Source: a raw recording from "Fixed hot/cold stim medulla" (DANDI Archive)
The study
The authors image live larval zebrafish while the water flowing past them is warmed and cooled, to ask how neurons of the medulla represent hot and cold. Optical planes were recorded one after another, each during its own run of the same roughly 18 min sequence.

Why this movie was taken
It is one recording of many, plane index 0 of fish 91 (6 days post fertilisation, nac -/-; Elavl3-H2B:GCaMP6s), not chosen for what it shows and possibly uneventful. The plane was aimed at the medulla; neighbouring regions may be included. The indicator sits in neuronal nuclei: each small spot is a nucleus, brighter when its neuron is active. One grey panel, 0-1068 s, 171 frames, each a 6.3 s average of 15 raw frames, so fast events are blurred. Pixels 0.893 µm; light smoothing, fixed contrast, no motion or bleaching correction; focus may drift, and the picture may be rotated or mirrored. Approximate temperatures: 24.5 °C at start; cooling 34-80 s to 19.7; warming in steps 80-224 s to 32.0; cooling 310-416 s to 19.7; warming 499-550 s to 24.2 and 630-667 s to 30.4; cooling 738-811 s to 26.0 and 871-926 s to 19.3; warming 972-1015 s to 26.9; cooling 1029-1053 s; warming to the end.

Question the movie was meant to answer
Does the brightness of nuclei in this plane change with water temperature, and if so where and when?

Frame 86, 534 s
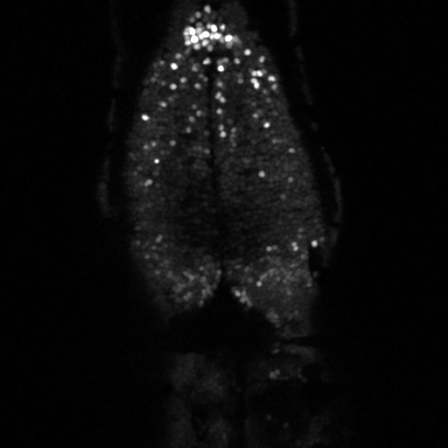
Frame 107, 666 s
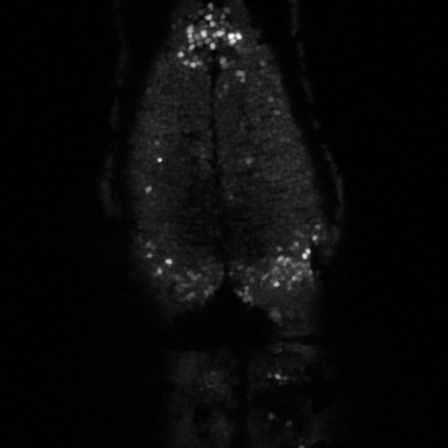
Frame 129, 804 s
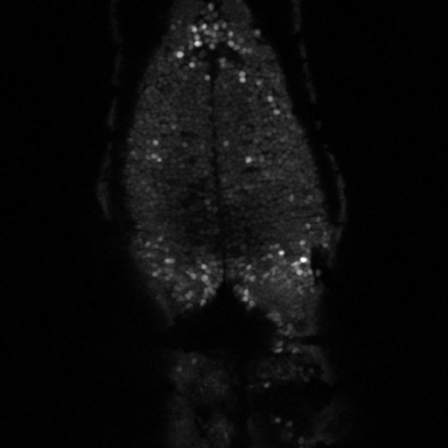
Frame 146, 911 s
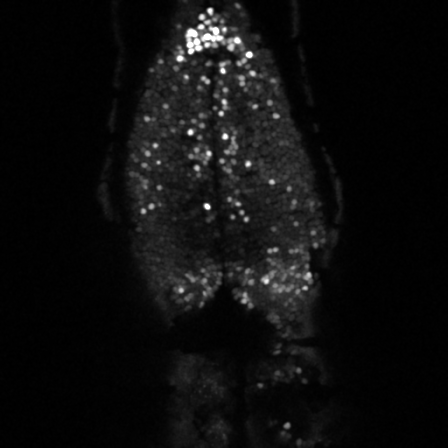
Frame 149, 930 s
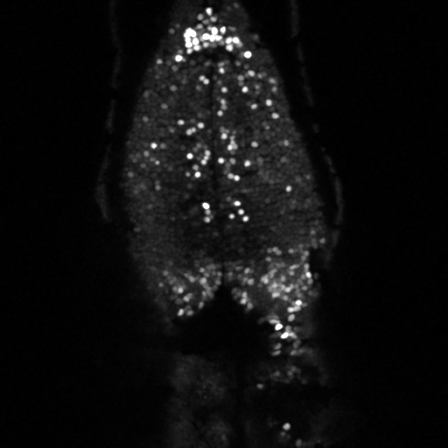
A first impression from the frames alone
The same sparse lateral medullary set appears to light in two separate rewarmings, as the cold group switches off. Seen: at 547 s (near 24 °C, end of the second cold rewarming) and again at 993 s (near 22 °C, third rewarming), several lateral nuclei are bright at what look like the same positions by eye. They include a bright cell far lateral on the side of the larger outer rostral group, another caudal to it, a caudolateral clump on that side, and two or three cells on the other side, one of them elongated. Most are weak in the cold holds and dim by 578 s and 1018 s although the water stays warm. Inference: this could be a transient rewarming or relief-from-cold ensemble, which the level-based description (only three strongly warm-correlated nuclei) would miss. A depth sweep as the tissue warms is the main alternative, because 993 s is softer and both frames fall during a temperature change.

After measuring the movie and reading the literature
Side hindbrain neurons flare as long cold ends
In one larval zebrafish, 17 neurons on both sides of the hindbrain that lit up for about 30 seconds when the water was rewarmed after a long cold spell were checked at the next such rewarming, and 12 of them lit again, while few responded to cooling or to further warming of already mild water.

Two tests this claim needs could not be run: there is no tail recording, and the sequence never varies cold duration independently of temperature. One came out weak: the first, brief-cold rewarming recruits only 4 of 17 cells. The claim is therefore limited to the two rewarmings after long cold, in one fish.

Within that limit the sighting is real. After registration on the dim-nucleus texture, frames at 540 s and 999 s are at similar depth (r 0.78). Of 396 lateral nuclei, 28 respond in the second rewarming and 27 in the third, and 16 are shared against 1.9 expected. Of 17 cells chosen on the second rewarming and dim in the cold hold, 12 light again in the third. Ten do so without responding to any of five control warmings and coolings. The response lasts about 30 s and rises as the paramedian cold group falls. Eleven of the 28 were also raised in the cold hold, and the caudolateral clump is active at other times, so the ensemble is less pure than described.

Depth does not explain it. Texture-similar frames before and after are dark. At the same positions in plane 1, a separate run, 14 of 17 cells light at the second rewarming, against 3-4 in matched cold and cooling frames. Plane 1 is weak for the first rewarming (5 of 17) and for the third, where the only matched frame is on the decay (4 of 17). Single-plane imaging excludes projection artefacts; 6.3 s averaging blurs onset but cannot repeat positions across runs. Amplitudes are in gamma-scaled display units.

Temperature alone fails: cooling through 24-22 °C lights 2 of 17. Warming rate alone fails: equally fast steps from 24, 25 and 29 °C light 1, 3 and 1. Coming out of cold, or warming while still cool, remains; release from inhibition or relief is untested.

Motor or arousal drive is the main rival. Smeared frames occur near 1000 s in all fish 91 planes. Against it, movement is near median during the second rewarming, and other large movements leave the cells dark. In fish 89 a similarly selected set fires at recording start and in 22 of 32 cells during warming from 25 °C; no other fish shows the specific pattern.

The source paper was not found, so its account is unknown. The nearest opened paper, PMC10624821, describes fly thermosensory neurons with transient responses to either direction of change. New here would be selectivity for rewarming after long cold in a fish medulla.

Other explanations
1. Depth sweep, about 3%. For: texture correlation to frame 88 falls to about 0.3 in cold holds. Against: depth-similar frames 92, 138-142, 168 (r about 0.7-0.8) are dark (1.6-2.0); plane 1 repeats rewarming 2 across frames 84-87.
2. Temperature band 22-24 °C, about 5%. Against: 2 of 17 light when cooling through it; steady 24-25 °C is dark.
3. Motor or arousal activity evoked by rewarming, about 32%. For: smeared frames near 999-1005 s in all four fish 91 planes; movement index is above median (0.08) at frames 159-162 (0.14-0.26...); in fish 89 a similarly selected set also peaks at 6 s without stimulus and near 640 s. Against: at rewarming 2 movement is near median (0.08-0.12) while the set is brightest; the other large movements (for example frames 94, 105, 110) leave it at 1.5-1.7; correlation of movement with the set outside rewarmings is 0.05. Tail flicks without displacement are not excluded.
4. General warming-rate cells, about 5%. Against in fish 91 plane 0: 1, 1 and 3 of 17. For in fish 89: 22 of 32 respond to warming from 25 °C. Slight excess at 25-30 °C in plane 0 in the coarser test (5 of 34, p=0.03).

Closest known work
Nearest opened: PMC10624821 (passages). Drosophila second-order TPN-III neurons fire transient bursts to heating or cooling, largely independent of baseline temperature, in steps followed by a return to baseline. Same: transient response to change rather than level. Differs and left as new here: the response is to rewarming from long cold, not to cooling or equally fast warming from mild water, in a vertebrate medulla.
PMC9946826 (opened, one keyword passage; abstract): mouse cortex has cool and warm cells with distinct temporal properties; the passage returned concerned training and does not settle whether cold-offset cells are reported.
PMC8490703 (listing only): rebound depolarisation in rat dorsal horn, a possible mechanism, not temperature.
PMC11332243 (listing only): human thermal contrast enhancement, perceptual analogue only.
From memory, unopened: larval zebrafish heat imaging with transient and sustained ON/OFF heat cells; a lead, not a test.

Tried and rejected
Rigid shift alone was insufficient; quadratic texture registration was used. The cell set of a check used both rewarmings and was circular for peak size; replaced by selection on rewarming 2 only. A check's before/after score was too strict for decaying transients, yet also gave some adverse overlap (plane 0: 7 of 35 rewarming-2 cells also scored on cooling 25-19 °C against 3.0 expected). A check used onset scores; against the reading there: plane 1 rewarming 1 12 of 50 (p=0.3), plane 6 rewarming 3 5 of 27 (p=0.2), fish 89 warming 24-29 °C 7 of 32 (p=0.004) and 25-30-step 22 of 32, fish 85 warming 9 of 28 (p=0.02) and cooling 11 of 28 (p=0.03). My earlier statement that all three rewarmings repeat was withdrawn: the mean rises in the first, but only 4 of 17 cells do. The 25-30 °C step had no depth-matched frame in plane 1. Fish 85 and 89 are imaged at other planes, so they do not test the same cell type.
Could processing create it? One optical plane, so no projection. 6.3 s averaging blurs onset and could merge brief motor bouts, but cannot place light at the same positions in two runs. The fixed 8-bit display with gamma 0.75 makes amplitudes non-linear, so ratios are display units, not dF/F. The whole 18 min was used, not an excerpt.

